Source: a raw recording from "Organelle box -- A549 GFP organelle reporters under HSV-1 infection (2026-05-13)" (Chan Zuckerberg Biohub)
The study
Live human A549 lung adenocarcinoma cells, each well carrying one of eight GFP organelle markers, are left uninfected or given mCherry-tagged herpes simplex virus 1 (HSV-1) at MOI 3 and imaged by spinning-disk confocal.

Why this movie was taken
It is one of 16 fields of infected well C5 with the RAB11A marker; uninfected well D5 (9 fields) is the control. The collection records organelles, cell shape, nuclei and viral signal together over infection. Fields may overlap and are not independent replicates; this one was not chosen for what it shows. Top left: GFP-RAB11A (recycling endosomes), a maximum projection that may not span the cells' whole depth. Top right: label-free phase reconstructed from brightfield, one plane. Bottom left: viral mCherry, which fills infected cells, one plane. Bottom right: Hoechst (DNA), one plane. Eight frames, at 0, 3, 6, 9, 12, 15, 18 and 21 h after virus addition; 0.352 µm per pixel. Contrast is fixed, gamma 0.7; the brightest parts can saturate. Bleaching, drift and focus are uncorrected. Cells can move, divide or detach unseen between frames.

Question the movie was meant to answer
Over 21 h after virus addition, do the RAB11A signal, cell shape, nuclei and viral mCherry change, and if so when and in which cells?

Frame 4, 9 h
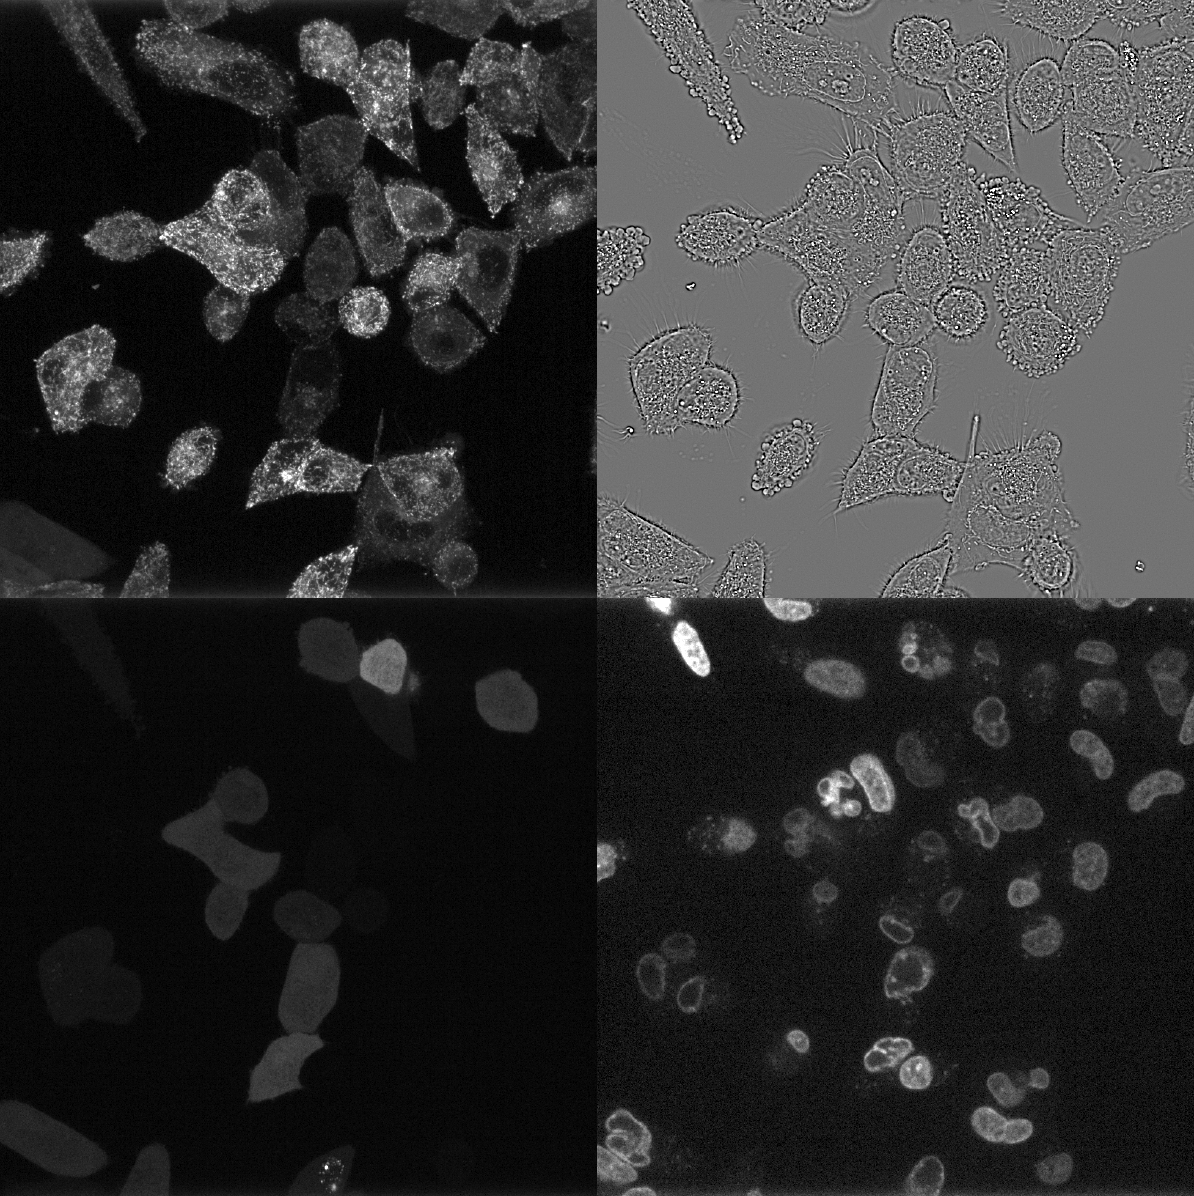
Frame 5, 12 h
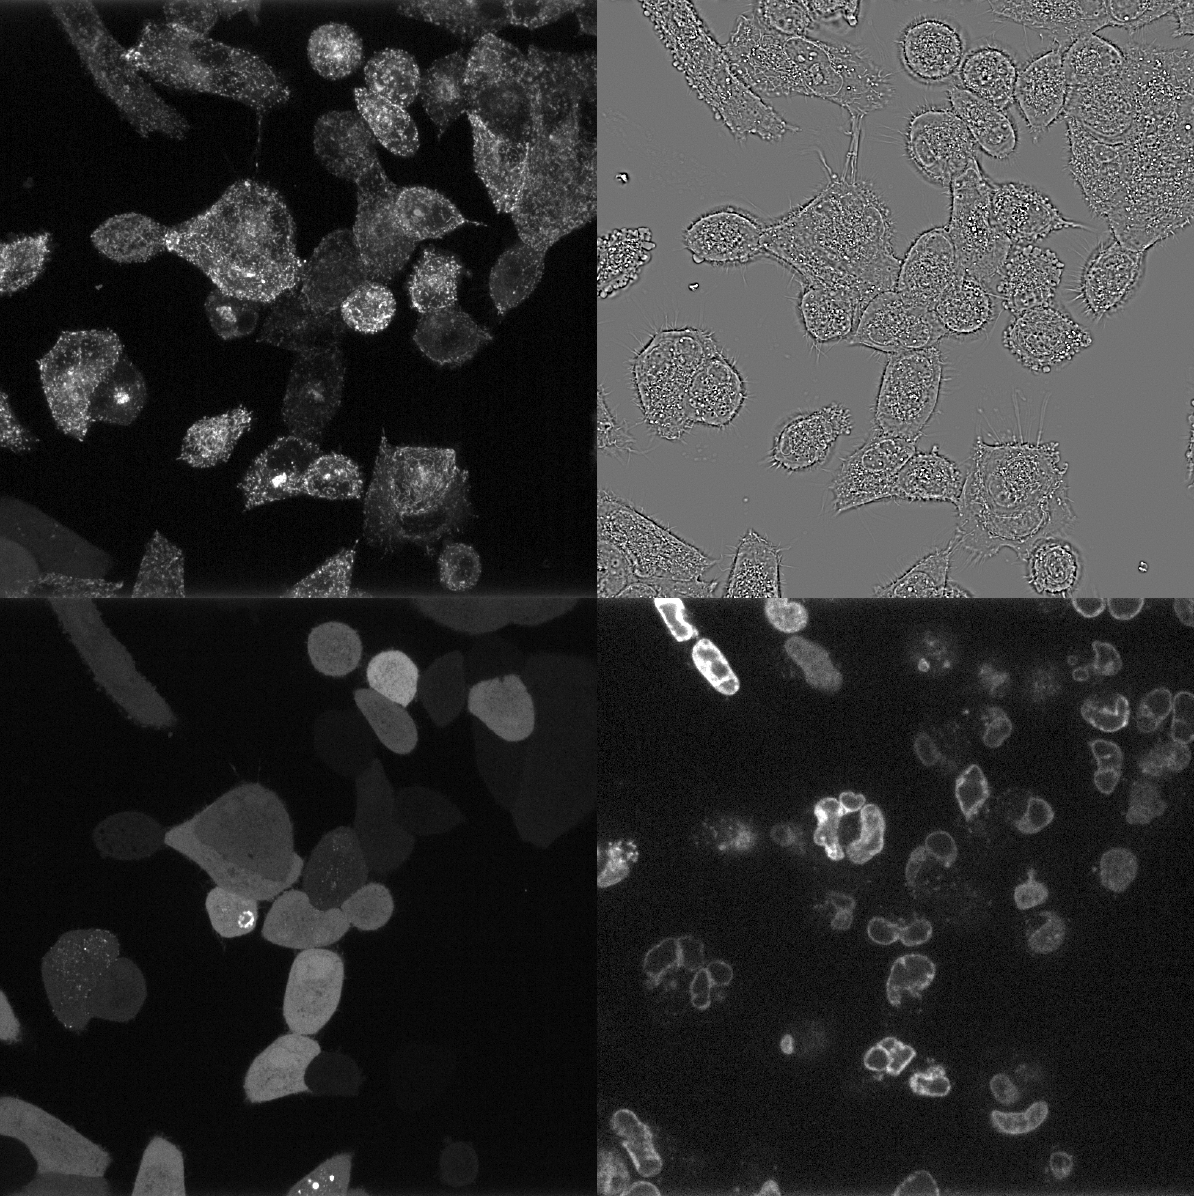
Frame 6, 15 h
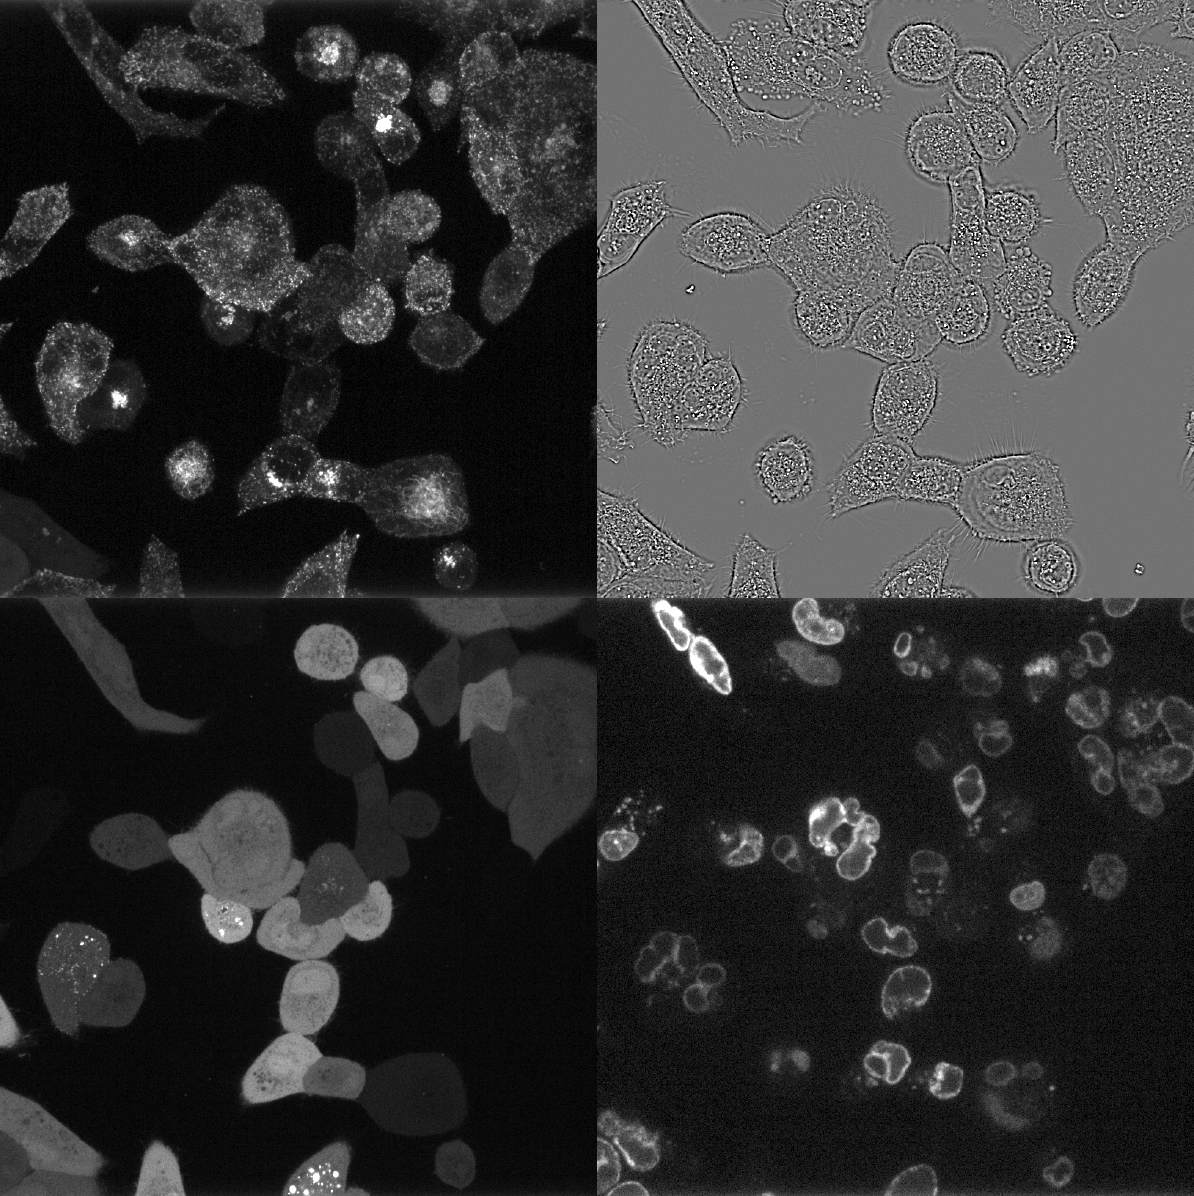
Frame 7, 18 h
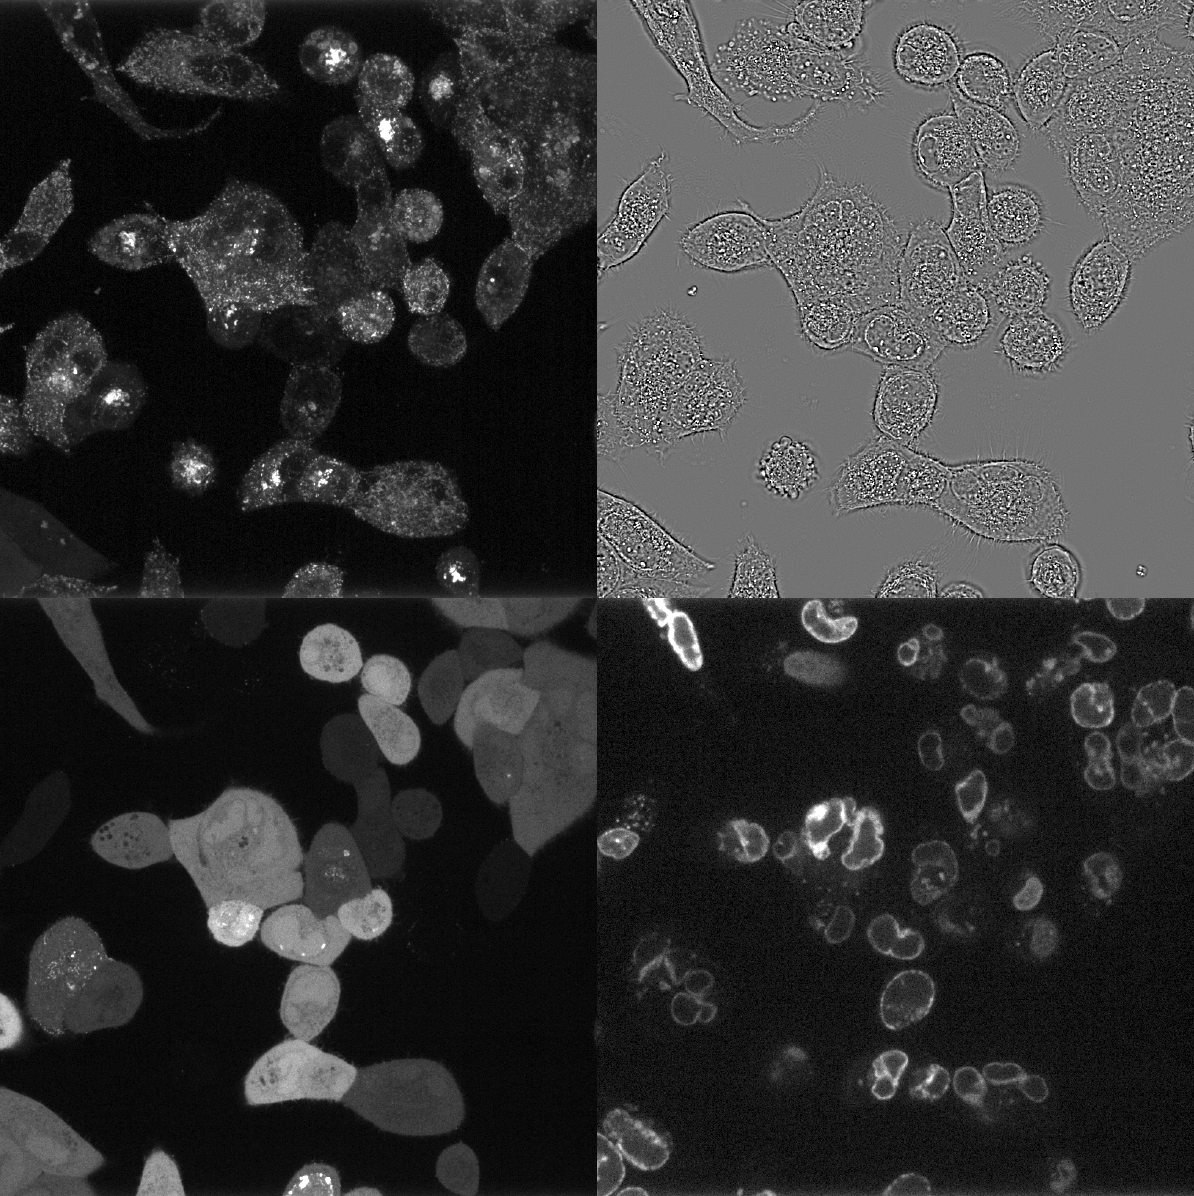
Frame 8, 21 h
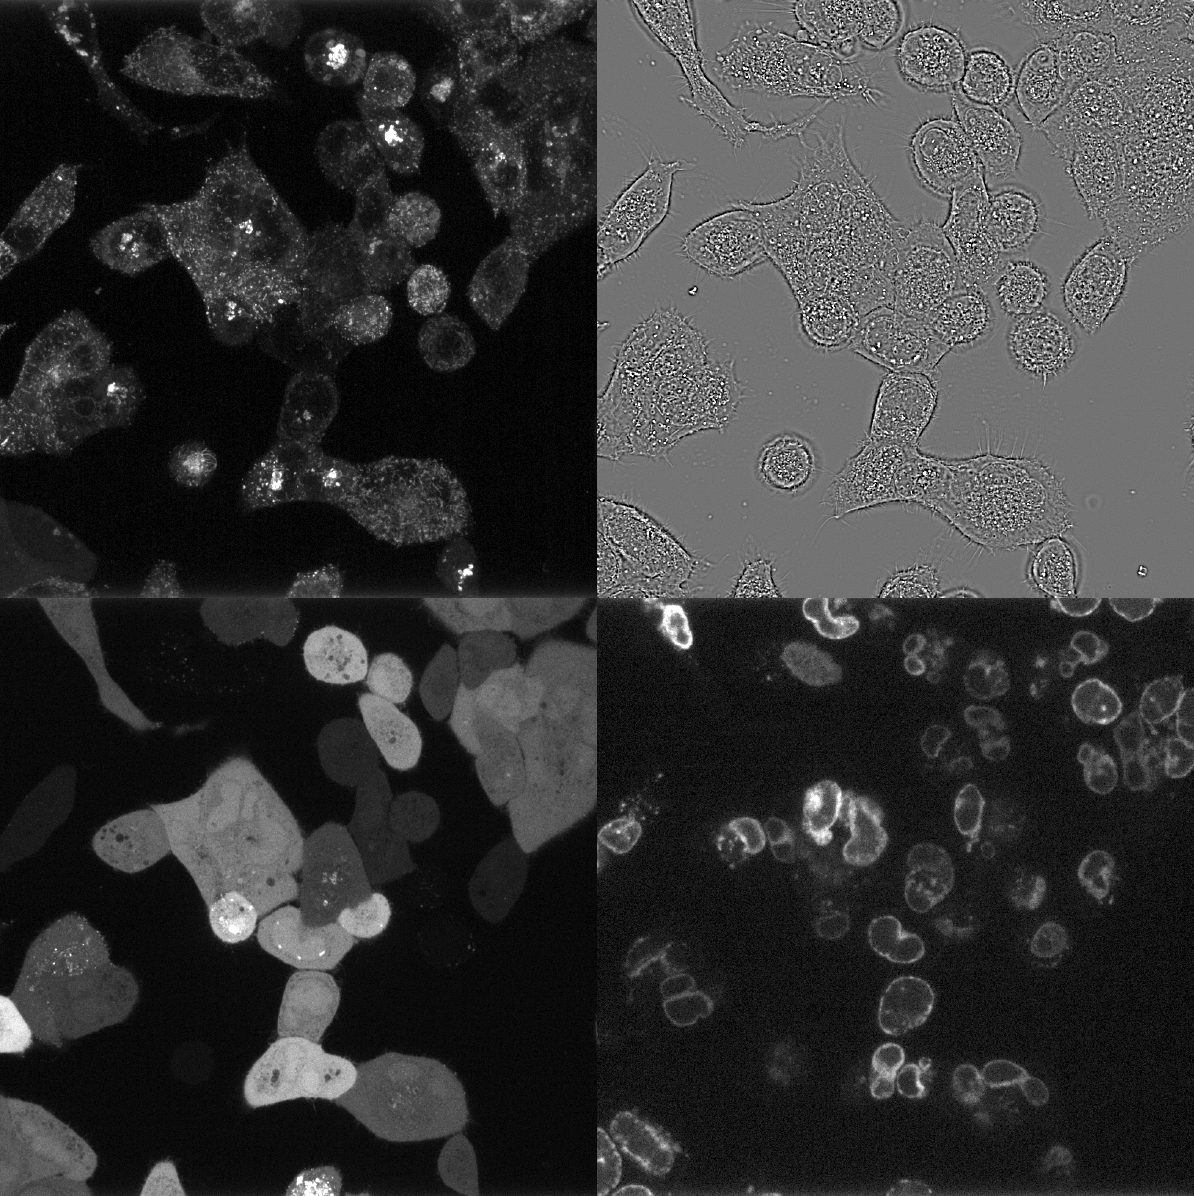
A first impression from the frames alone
Infected cells appear to fuse, but only with certain neighbours. Seen: by 12 h a positive central cell and a negative neighbour share one evenly filled mCherry body containing both sets of nuclei. The right island becomes a sheet with at least five nuclei and no internal mCherry borders. The joined lower pair loses its sharp mCherry step between 15 and 18 h, and its nuclei touch by 21 h. Known: HSV-1 glycoproteins can fuse membranes, but large syncytia are more typical of mutant strains than untreated wild type, and the strain is not given. Inference: true fusion is likelier than overlap plus catch-up expression, because signal levelling is followed by nuclei coming together.

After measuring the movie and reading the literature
Some herpes-infected lung cells probably fuse with neighbours
In one field of lung cells infected with red-labelled herpes virus, one contact very probably merged two cells and three others may have, but sister fields show separate cells briefly reaching equal brightness, so fusion is likely rather than proven.

What would prove fusion, a membrane marker, tracer transfer or z-stacks, is not available in these movies. Three weaker tests were run: losing a brightness step is not sufficient, nuclear approach fails, and GFP levelling is mixed. The verdict below is therefore a likelihood.

Herpes simplex virus carries proteins that can fuse membranes, yet fusion is said to be rare in HSV-1 infection (PMC5962101). I examined 7 contacts in this A549 field. Four look merged and three keep unequal levels to 21 h.

The strongest case is the central body. At 9 h a round mCherry-positive cell (48 units) abuts a negative one (0.3). At 12 h one disc holds both nuclei, at 110 and 104 units. Of 18 other regions in four fields that turned positive in the same interval, one reached that level, at an image edge. GFP-RAB11A differed 2-4-fold between the two cells at 9 h and was nearly level outside the nuclei at 12 h, but became unequal again later. GFP is also a projection, which could blend stacked cells. Fusion is still the likeliest reading, about 75%.

The first reader overstates the rest of this body. The adjoining crescent-shaped cell was not level with the disc at 12 h; it equalised by 18 h with a dark seam still present. Overlap explains that about as well as fusion.

The right-hand sheet was separate cells with gaps at 9 h and one sheet at 12 h with equal mCherry at first detection. No step was ever seen to be lost, and later values drift apart slightly.

The lower pair is ambiguous. Its log2 ratio runs 3.22, 0.72, 0.25, -0.14, which independent catch-up would also give, though the border is undetectable at 18 h. Its nuclei were already in contact at 6 and 9 h, before levelling, so the reader's deciding argument fails.

The sister fields gave no established fusion in 3 of 3. In C5_3 a border vanishes at 15 h (148 against 177) and returns at 18 h (157 against 363); in C5_7 a small cell overtakes a large one. Uninfected cultures contain nuclear clusters.

At least one true fusion among the four is about 80% likely. That some contacts persist is seen; a rule for which merge is untested, and only one contact joins an expressing to a negative cell. The viral cause is inferred. A syncytial mutant's preference for uninfected neighbours is already reported, and syncytial variants arise readily in culture (PMC12499918). The strain is not named. This is a modest new case of known biology; the archive's phase and GFP z-stacks are the next check.

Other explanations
(a) Catch-up expression with level crossing: demonstrated in C5_3 and C5_7. Fits the lower pair almost as well as fusion (about 40%); fits the disc poorly (about 10%; 1 of 18 comparable rises, a check, and it must also match the partner).
(b) Overlap or engulfment in one plane: supported for crescent + disc by the lasting seam and unequal GFP, about 45%; about 15% for the two-nucleus disc.
(c) Pre-existing multinucleate A549 cells or division: both uninfected fields show nuclear clusters, one a two-to-four-nucleus rosette with phase borders partly visible. Nuclear clustering is therefore weak evidence. It does not explain sheet cells separate at 9 h.
(d) Contact and respreading of similarly timed cells: for the sheet about 30%, since no step was ever seen to be lost.
(e) Processing: GFP is a maximum projection and can blend stacked cells, so its levelling at 12 h is not decisive. mCherry and Hoechst are single planes, so a tilted or overlying membrane could be missed. Gamma was undone; saturation is excluded for the measured bodies. Three-hour sampling hides the events themselves.

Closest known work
Nearest: PMC5962101 (opened, passages read): HSV-1 in Vero cells; fusion is rare in HSV-1 infection, gB, gK, UL20 and UL24 mutations or salubrinal cause syncytia, and gB mutant A855V prefers fusing with adjacent uninfected cells. Same: HSV-1 cell fusion with a neighbour preference. Differs: fixed Vero cells and nuclei counting. Left as new here: only apparent fusion in untreated live A549 cells with an unnamed strain, followed by mCherry level.
PMC12499918 (opened, passages read): rapid evolution of syncytial gK and gB variants in Vero culture. Same: syncytia arise readily in HSV-1 stocks. Differs: plaque and evolution study.
PMC13556964 (opened, passages read): review of syncytium-forming HSV-1 in tumour cells.
PMC10675736, PMC10892784 (openings only): glycoprotein effects on HSV-1 syncytia and fusion.
PMC5676043 (opening only): cell-to-cell variability of HSV-1 gene expression, relevant to catch-up.

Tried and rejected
Nuclear contact as proof: rejected, same contact before levelling. Loss of a step as proof: rejected, false merge in C5_3. My first reading that GFP simply blends in the disc: withdrawn after measurement; nearly level outside nuclei at 12 h, unequal later. Seam search: low contrast for a known-separate contact (0.22 vs 0.15 in single-cell cytoplasm), and steps are often captured by outer edges, so absence of a seam is weak evidence. Misplaced spots in a check (C5_3 right, C5_7 large cell, disc at 15 and 21 h) were replaced in a check, where one 21 h C5_3 spot is still off-cell. The base-rate regions in a check come from automatic segmentation without tracking. No census of all interfaces was made.

